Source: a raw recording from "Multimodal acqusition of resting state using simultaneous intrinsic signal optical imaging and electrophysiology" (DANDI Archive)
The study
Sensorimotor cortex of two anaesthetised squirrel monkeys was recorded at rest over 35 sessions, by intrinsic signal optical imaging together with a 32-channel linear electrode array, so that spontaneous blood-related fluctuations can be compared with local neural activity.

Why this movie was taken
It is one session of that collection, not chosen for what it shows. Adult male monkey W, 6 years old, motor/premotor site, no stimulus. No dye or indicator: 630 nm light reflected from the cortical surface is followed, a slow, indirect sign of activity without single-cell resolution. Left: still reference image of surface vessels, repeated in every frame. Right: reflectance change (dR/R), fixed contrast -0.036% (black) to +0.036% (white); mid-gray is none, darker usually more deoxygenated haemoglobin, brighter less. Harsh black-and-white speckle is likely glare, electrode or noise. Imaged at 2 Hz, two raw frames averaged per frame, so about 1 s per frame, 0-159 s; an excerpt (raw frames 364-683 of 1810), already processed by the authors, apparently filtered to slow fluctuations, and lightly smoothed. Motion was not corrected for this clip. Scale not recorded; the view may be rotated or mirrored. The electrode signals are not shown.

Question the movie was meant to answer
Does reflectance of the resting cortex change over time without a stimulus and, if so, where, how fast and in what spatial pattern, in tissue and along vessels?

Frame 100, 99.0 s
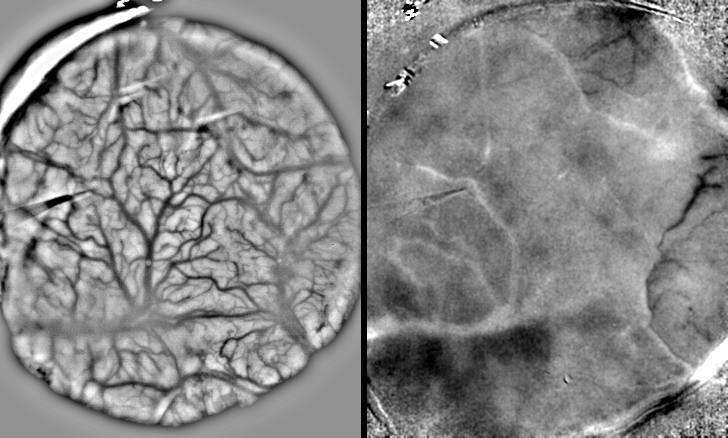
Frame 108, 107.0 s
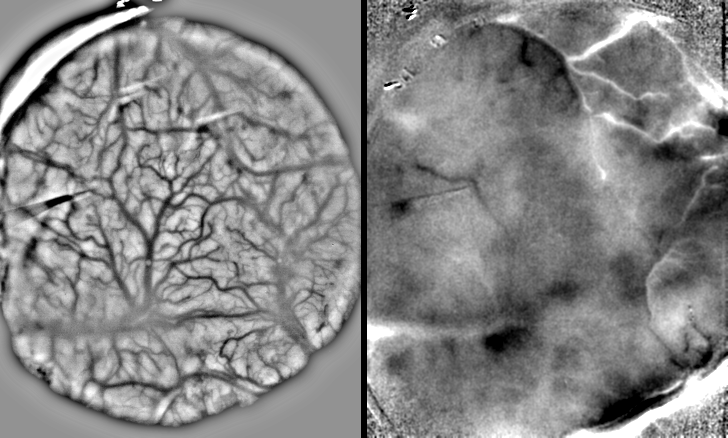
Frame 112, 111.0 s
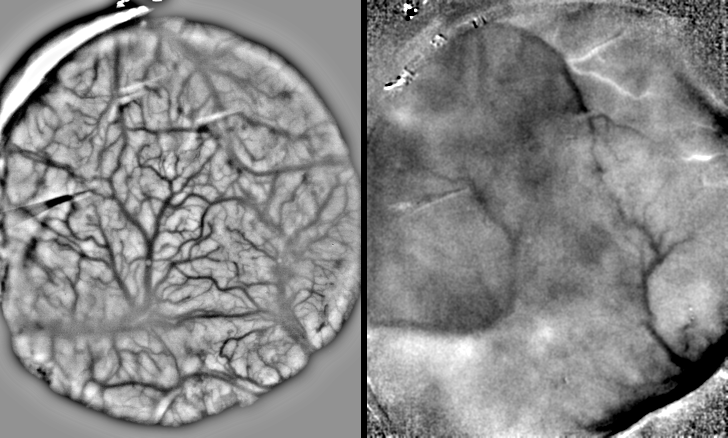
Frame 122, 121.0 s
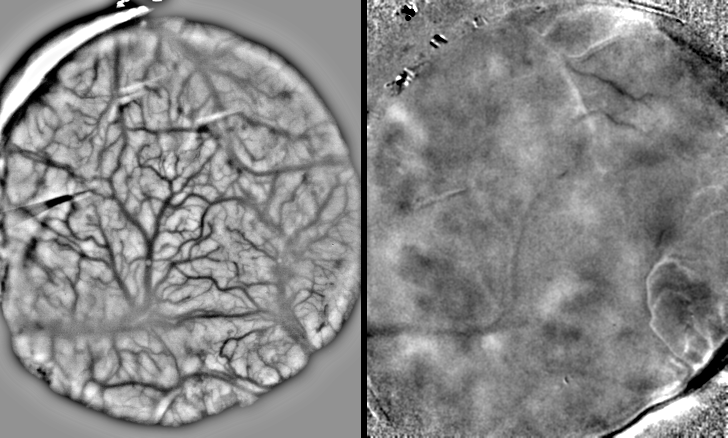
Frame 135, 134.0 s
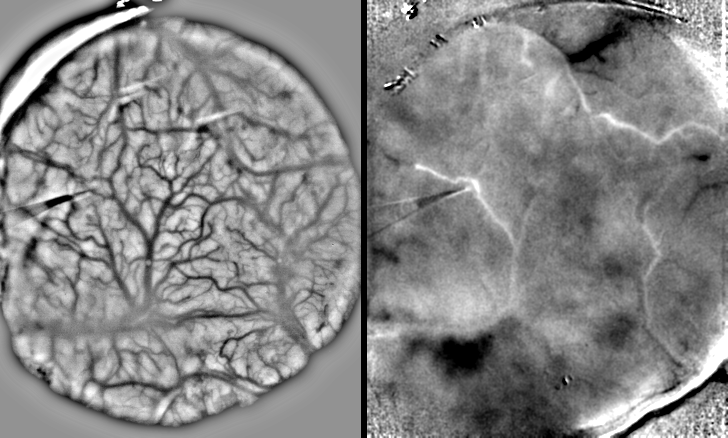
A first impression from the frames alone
A fixed sharp tissue border, away from the trunk, limits both dark and bright events. Frames: at 95-99 s the dark patch ends at an abrupt edge roughly perpendicular to the trunk. At 113 s a saturated bright patch ends close to the same place, and at 149 s the bright patch has a sharp rounded edge there. A thin curved line resembling a small vessel lies near that edge at 81 s and 154-156 s. The notes explain only the border along the trunk, where trunk motion is a concern. Inference: opposite-sign events sharing one edge suggest a fixed vascular territory, perhaps fed by one pial arteriole, rather than diffuse patches that happen to stop there. This is stronger evidence for parcellation than the trunk border, because no large vessel lies at this edge.

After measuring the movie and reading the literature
A tissue-fixed edge where resting blood signals stop
In one resting monkey's cortex, 13 of 18 slow dark or bright blood-related swings in two sessions had their steepest edge on the same short line, which stayed with the tissue, but it was not seen in a third session and its cause (a natural blood-supply limit, a local lesion or a hidden structure) is untested.

What could not be tested comes first: no arteriolar map, electrode signal or full recording was available, so the cause of this border is unknown, and the third testable condition, a session of the same site at another time (rec_16217874), came out against it (2 of 7 events, no ridge), though with poorer registration and abnormal-looking tissue.

The border itself is real but intermittent. Of nine strong swings in the bed beside the trunk, seven (four of four bright, three of five dark) had their steepest edge within 2 px of one line, where chance is 24% and lines 6-18 px away score 0-2. Row by row, the dark patch at 95-99 s and the bright patch at 148-154 s lie on the same pixels. The 113 s patch is looser, frame 87 misses, and there is no ridge in the first third.

It belongs to the tissue. In rec_16217860, with the view shifted about 64 px, the line mapped through the vessels catches six of nine events and carries the tallest ridge within 30 px. Signal amplitude nearly halves across it in both sessions. But in the main movie it mainly limits the left bed: right-side events end there in 3 of 13 cases (8 of 12 in the replicate), and the two sides stay correlated at zero lag (0.80). It is an amplitude step rather than a wall between independent territories. Since the data appear band-filtered, dark and bright events may be halves of one fluctuation, so agreement of signs is not fully independent evidence.

Motion sharpens it (ridge ratio 2.84 in high-motion against 1.69 in low-motion frames) but 1.98 survives regression. The late thin arc coincides with the largest displacement and is weak evidence for a vessel. A static luminance edge, the margin of a dark blotch, lies within 1-2 px of the ridge. Yet such edges are dense there and do not in general make ridges (r = 0.09), so this is suggestive only.

I put a local structural margin at about 0.45 and a natural vascular territory at about 0.33, both inference. The claim covers one place in one monkey. The record does not report it and no source paper was found; the nearest opened paper, PMC10622145, describes separable evoked patches but, in the passages read, no such border.

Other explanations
(1) Natural arteriolar or venous territory limit (about 0.33). For: opposite signs, tissue-fixed, amplitude step, correlation lower across the edge than at equal distance within (0.74 vs 0.91-0.94; 0.60 in rec_16217860). Against: in the main movie r = 0.80, zero lag; right-side events stop there in only 3 of 13; failed in rec_16217874; no feeding vessel shown.
(2) Motion of a static luminance edge alone (about 0.12). For: motion dependence of the ridge, luminance edge within 1-2 px. Against: steps extend tens of pixels; ridge 1.98 after regression; motion explains 19% of step variance.
(3) Optical attenuation of the right side by a membrane (part of the preferred account). For: slope 0.44, zero lag. Against: vessels to the right are sharp in both positive sessions; right side has its own variance (residual SD 14-18).
(4) Neuronal or areal border (about 0.05): no electrode data.
(5) Window, meniscus, sensor or clipping (<0.02): view shift of 64 px and low clipping.
(6) Chance from choosing the place by eye (about 0.05): null 1.75% and 5.3%, but the second session was tested at a line fixed beforehand.

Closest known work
Nearest opened: PMC10622145 (keyword passages; eLife 2023, macaque M1/PMd intrinsic imaging). Same: method family, artificial dura, darkening patches that stay spatially separable, signals in major vessels, brief motion artefact. Differs: task-evoked, trial-averaged, another species; the passages read describe no sharp tissue-fixed border shared by opposite-sign resting events. What is left as new is only that border, in one monkey at one place.
Not opened, abstracts only: PMC12285523 and PMC10423917 (low-frequency vascular oscillations, mice, no fixed borders mentioned in what was shown); PMC5167001 (millimetre-scale resting circuits in monkey S1, fMRI); PMC12159494 (haemodynamic waves with local inflammation, rat).
From memory only, untested: pial-arteriole vasomotion parcellating cortex.

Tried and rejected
Clipping (<0.5% main, about 1.3% rec_16217860). Window or sensor edge. The vein just left of the line as the edge: about 6-8 px away after the offset, different curve. Motion as sole cause. Static luminance edges as a general source of ridges: r = 0.09. Per-frame tanh fits as a position test: too loose, replaced by row tracing and event counts. Repeat in rec_16217874 failed. rec_16217878 unusable.
Could data preparation have made it? Two-frame averaging and 0.7 px smoothing can only blur an edge; 8-bit display clipping is too rare. The authors' slow filter can make opposite-sign half cycles, so 'both signs' is weaker than it looks. Their spatial processing, if any, is unknown. The excerpt (160 of 905 averaged frames) limits the counts and could over- or under-state how often the edge appears. Not run: whole-recording average, angiography or speckle map, electrode comparison.

